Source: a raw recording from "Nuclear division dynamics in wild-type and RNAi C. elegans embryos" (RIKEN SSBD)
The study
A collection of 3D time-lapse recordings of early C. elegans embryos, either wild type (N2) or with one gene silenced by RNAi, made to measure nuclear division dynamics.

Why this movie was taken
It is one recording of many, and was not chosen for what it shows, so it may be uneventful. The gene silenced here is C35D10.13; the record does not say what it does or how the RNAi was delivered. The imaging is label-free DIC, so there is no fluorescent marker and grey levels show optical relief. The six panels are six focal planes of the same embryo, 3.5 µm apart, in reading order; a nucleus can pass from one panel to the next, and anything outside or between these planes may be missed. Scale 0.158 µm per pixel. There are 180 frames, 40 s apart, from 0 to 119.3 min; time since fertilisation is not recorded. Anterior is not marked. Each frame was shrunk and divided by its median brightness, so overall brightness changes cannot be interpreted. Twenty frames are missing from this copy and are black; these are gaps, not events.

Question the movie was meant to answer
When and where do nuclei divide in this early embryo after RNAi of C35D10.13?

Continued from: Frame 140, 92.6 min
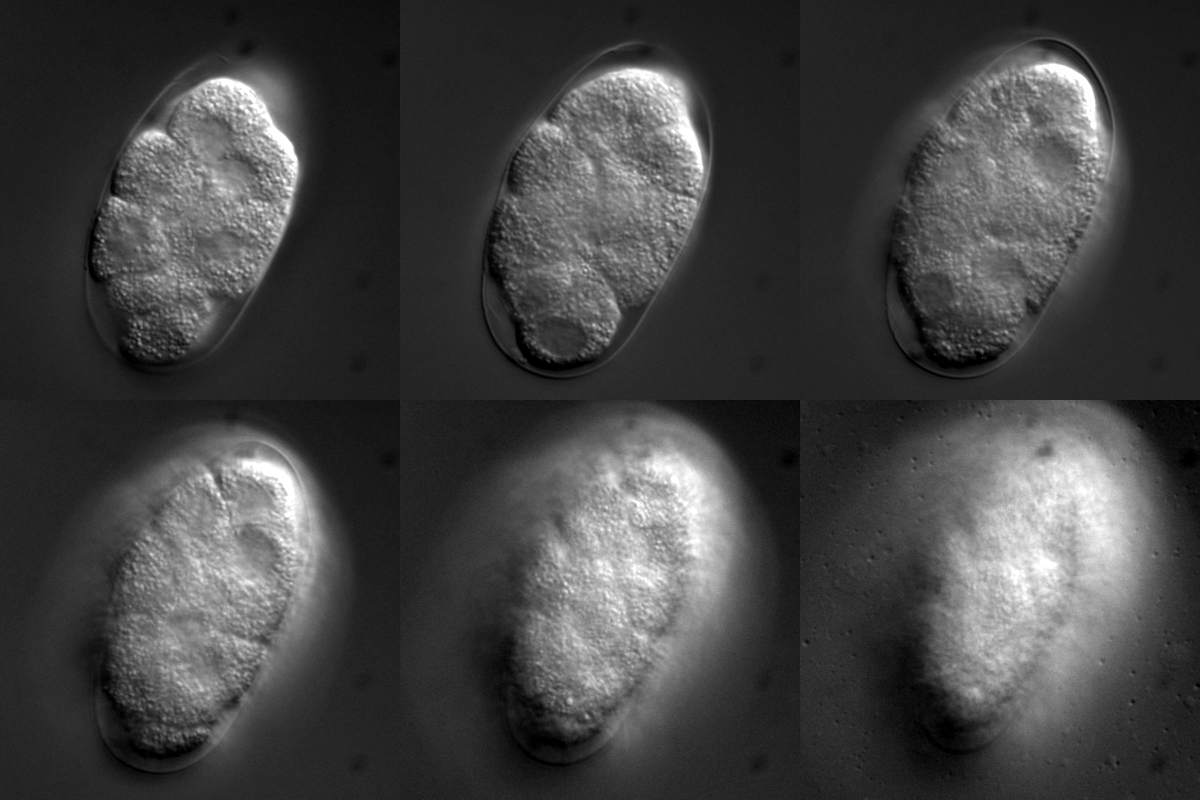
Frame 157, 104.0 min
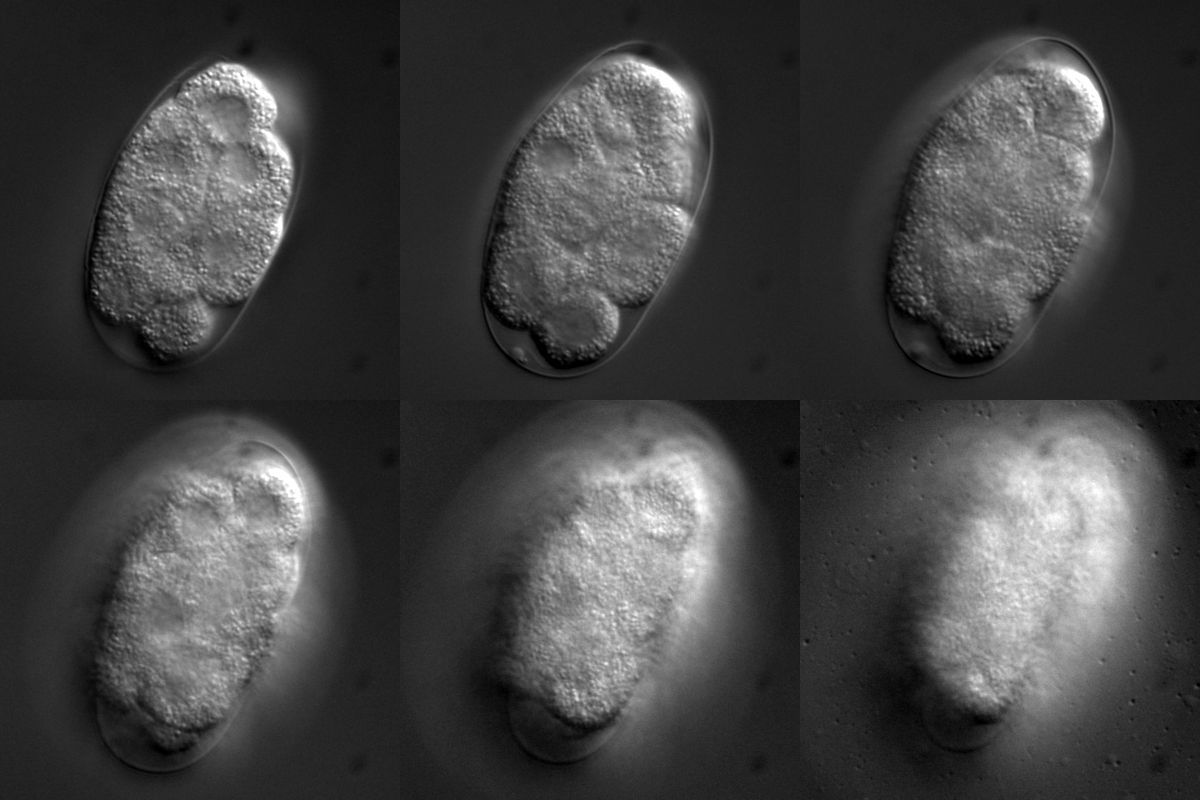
The ventral cells have finished the divisions begun before 92.6 min, while anterior AB cells approach their next round. The ventral clefts fill in by 96.6 min and a clear nucleus re-forms on the posterior ventral flank, probably in an MS daughter, supporting cytokinesis followed by adhesion and relaxed cortical tension.

The anterior ventral cell next to the polar cell shows a broad nucleus at 96.6–98.6 min and is a rounded sphere at 102.0 min; by 104.0 min its circular outline and nuclear edge are blurred, suggesting mitosis. A shallow nucleus on the anterior dorsal flank also loses its edge between 102.0 and 104.0 min as its cell bulges outward, probably entering mitosis. Neither shows resolved daughters. The cell at the anterior pole rounds up but keeps its nucleus, so these AB cells are no longer in step.

At the other end, the very broad dorsal nucleus, probably C's, loses its edge by about 101 min, consistent with mitotic entry after MS and E. A smoother cell at the posterior pole, probably P3, borders it without furrowing. The posterior dorsal cleft deepening by 104.0 min separates cells whose nuclei were already distinct, so it reflects reshaping rather than new cytokinesis.

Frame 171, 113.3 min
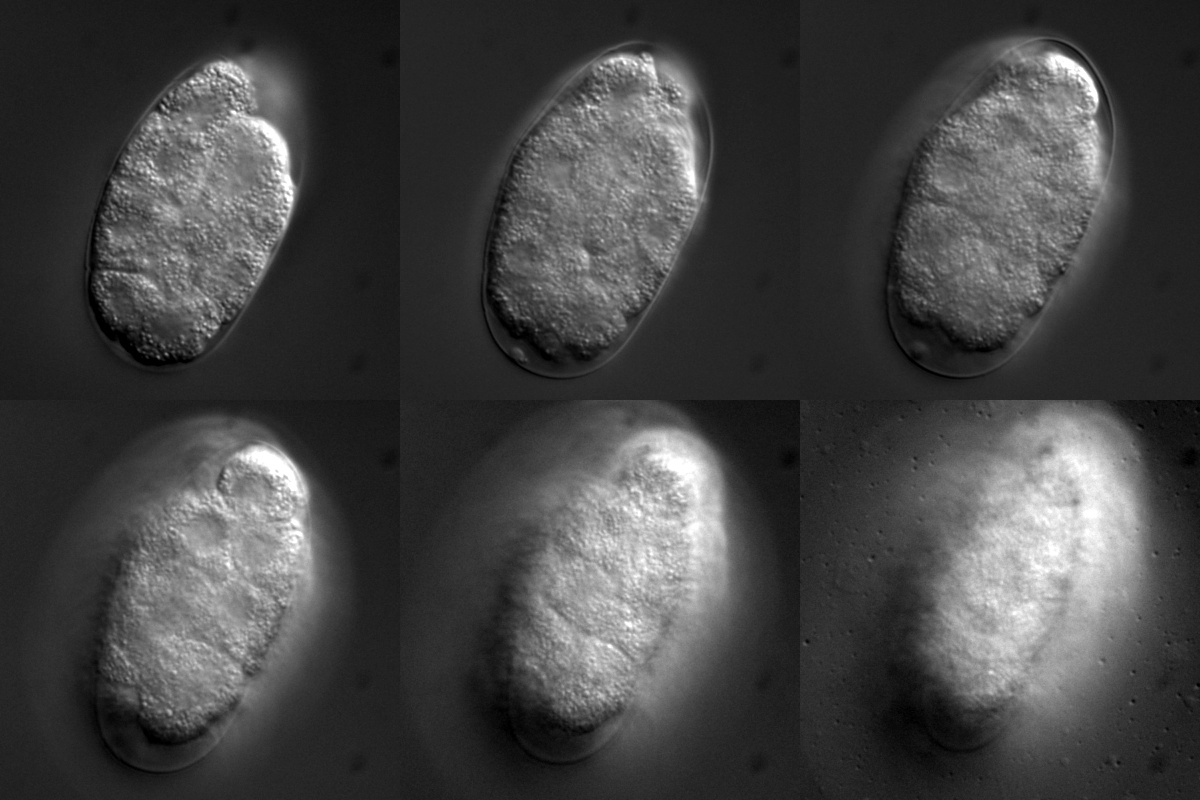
The anterior AB cells are probably completing the divisions approached at 104.0 min, while mitosis spreads through other cells. The cell on the anterior dorsal flank keeps its bulge until about 107.3 min, then flattens by 110.0 min. By 112.0–113.3 min, small smooth discs appear on both anterior flanks and a boundary crosses the shallow ventral side, suggesting re-formed nuclei after cleavage, although neither furrow was seen directly.

Toward the posterior, a dorsal cell rounds up at 107.3 min and loses its outline by 110.0 min, as does a deeper mid-embryo cell; an oblique boundary in that deep plane by 113.3 min supports cleavage there, but daughter pairs are not resolved. A nucleus is distinct again in C's dorsal territory by about 108–112 min, so C has probably divided. The deep cell at the posterior pole becomes a sharper sphere yet keeps a clear nuclear area. Its place makes it the best candidate for P3, still undivided some 50 min after its birth, as expected of the slow germline lineage.

The anterior polar cell's nucleus persists to about 111 min, now in the shallowest plane. By 113.3 min the cell has spread against its neighbours and its nuclear edge is blurred: adhesion and repacking, or mitotic entry.

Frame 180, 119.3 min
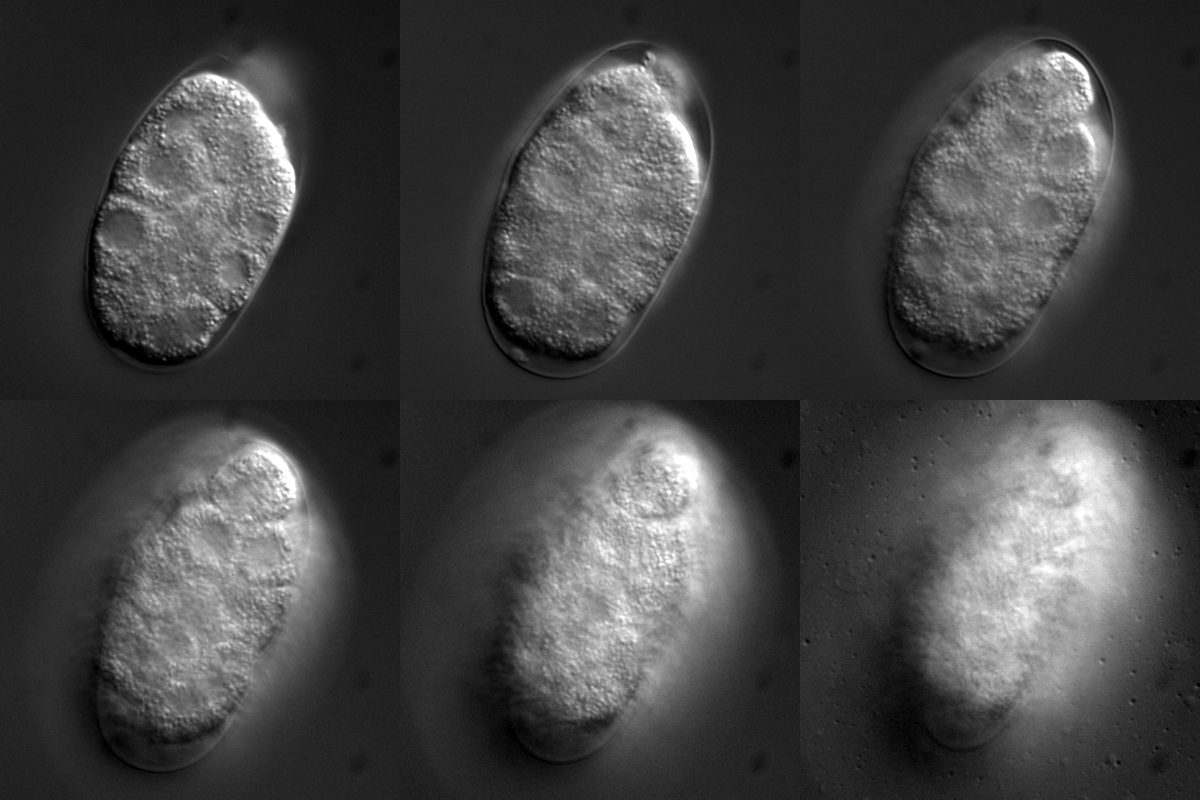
Most of the embryo is leaving the mitotic round of the last note and rebuilding interphase nuclei as the recording ends. The anterior-flank discs sharpen, the dorsal one by 114.6 min and the ventral one by 116.0 min, then stay well bounded, so they are nuclei. This strengthens the case for unseen anterior cleavages.

A boundary crosses the dorsal flank in a middle plane around 116.0–117.3 min, and separate discs lie along that flank by 118.6–119.3 min. These are probably new AB or C daughters, though cells shifting in depth could contribute. The shallow posterior cleft fills in as cells press together. The deep sphere at the posterior pole, the P3 candidate, shows no distinct nucleus from about 117.3 min, perhaps because it is entering mitosis at last, but it does not visibly cleave.

The anterior polar cell regains a clear nucleus from 114.6 to 118.6 min. It may have divided across depth in between or only changed shape; no daughter pair settles this. Division order and geometry look normal through the birth of P3 and C, and the AB-before-MS/E order that follows does too, but the pace is slower than in wild type.

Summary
The zygote sorted its cortex and cytoplasm, then divided unequally and asynchronously. Its cortex ruffled at 0 min, pseudocleaved deeply by 4.0 min and relaxed by 9.3 min, after the pronuclei met near 8.0 min. The pair centred by 12.0 min, a long-axis spindle elongated at 15.3–16.7 min, and the zygote cleaved by about 19.3 min into a larger AB and smaller P1. AB cleaved around 32–34 min and P1 by 35.3 min, making the four-cell diamond. Nuclei then grew while the cells pressed together. ABa and ABp cleaved by 50.7 min, EMS by 54.7 min into MS and E, and P2 at 60.0–60.7 min into a small polar cell, probably P3, and a larger C. AB daughters divided again from about 76 to 82 min, the presumed MS and E at about 84–93 min, probably C at about 101–108 min, and anterior AB cells at about 102–114 min.

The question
Mostly for the early divisions. The zygote furrows at 16.7–19.3 min along the long axis; AB divides obliquely around 32–34 min, and P1 lengthwise between 34.0 and 35.3 min. ABa and ABp divide across depth between 50.0 and 50.7 min, EMS lengthwise at 54.0–54.7 min, and P2 unequally at the posterior end from 60.0 min. Nuclear loss precedes these cleavages where visible. Later divisions have approximate times and tentative lineages, because missing frames and blurred deep planes hide daughters.

Order and geometry resemble wild type, but the pace does not. Successive AB intervals are about 15, 18.5 and 26–30 min, against about 13, 12–14 and 15 min in two wild-type embryos recorded the same way. Another embryo with the same RNAi ran at about 12–13, 14 and 16 min, so this slowing cannot be assigned to C35D10.13.

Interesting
1. AB cycles lengthen progressively, reaching nearly twice the wild-type interval, while division order is kept. Cooling, imaging stress or variable RNAi strength could explain it. The slowing is clear; its cause is unknown. Time N2 and RNAi siblings side by side at a logged temperature.

2. The zygote's pseudocleavage furrow deepens enough to span several planes at 4.0 min, yet fully relaxes by 9.3 min. It could reflect strong cortical actomyosin contractility or ordinary variation. The event is secure; its cause is not. Measure furrow depth and NMY-2::GFP flow in sibling N2 and RNAi embryos.

3. At 46.0 min, EMS's nucleus lies near its outer cortex while ABp bulges toward it. Neighbour pressure or microtubule pulling could position it. The displacement is fairly clear; the mechanism is a guess. Image membranes and centrosomes together, and test whether severing EMS's microtubules recentres the nucleus.

4. A deep, round cell occupies the posterior pole at 119.3 min, where P3 was born at 60 min. It is probably P3 nearing a late division, but it was not followed in every frame. PGL-1::GFP with a histone marker, imaged through full depth, would identify it.

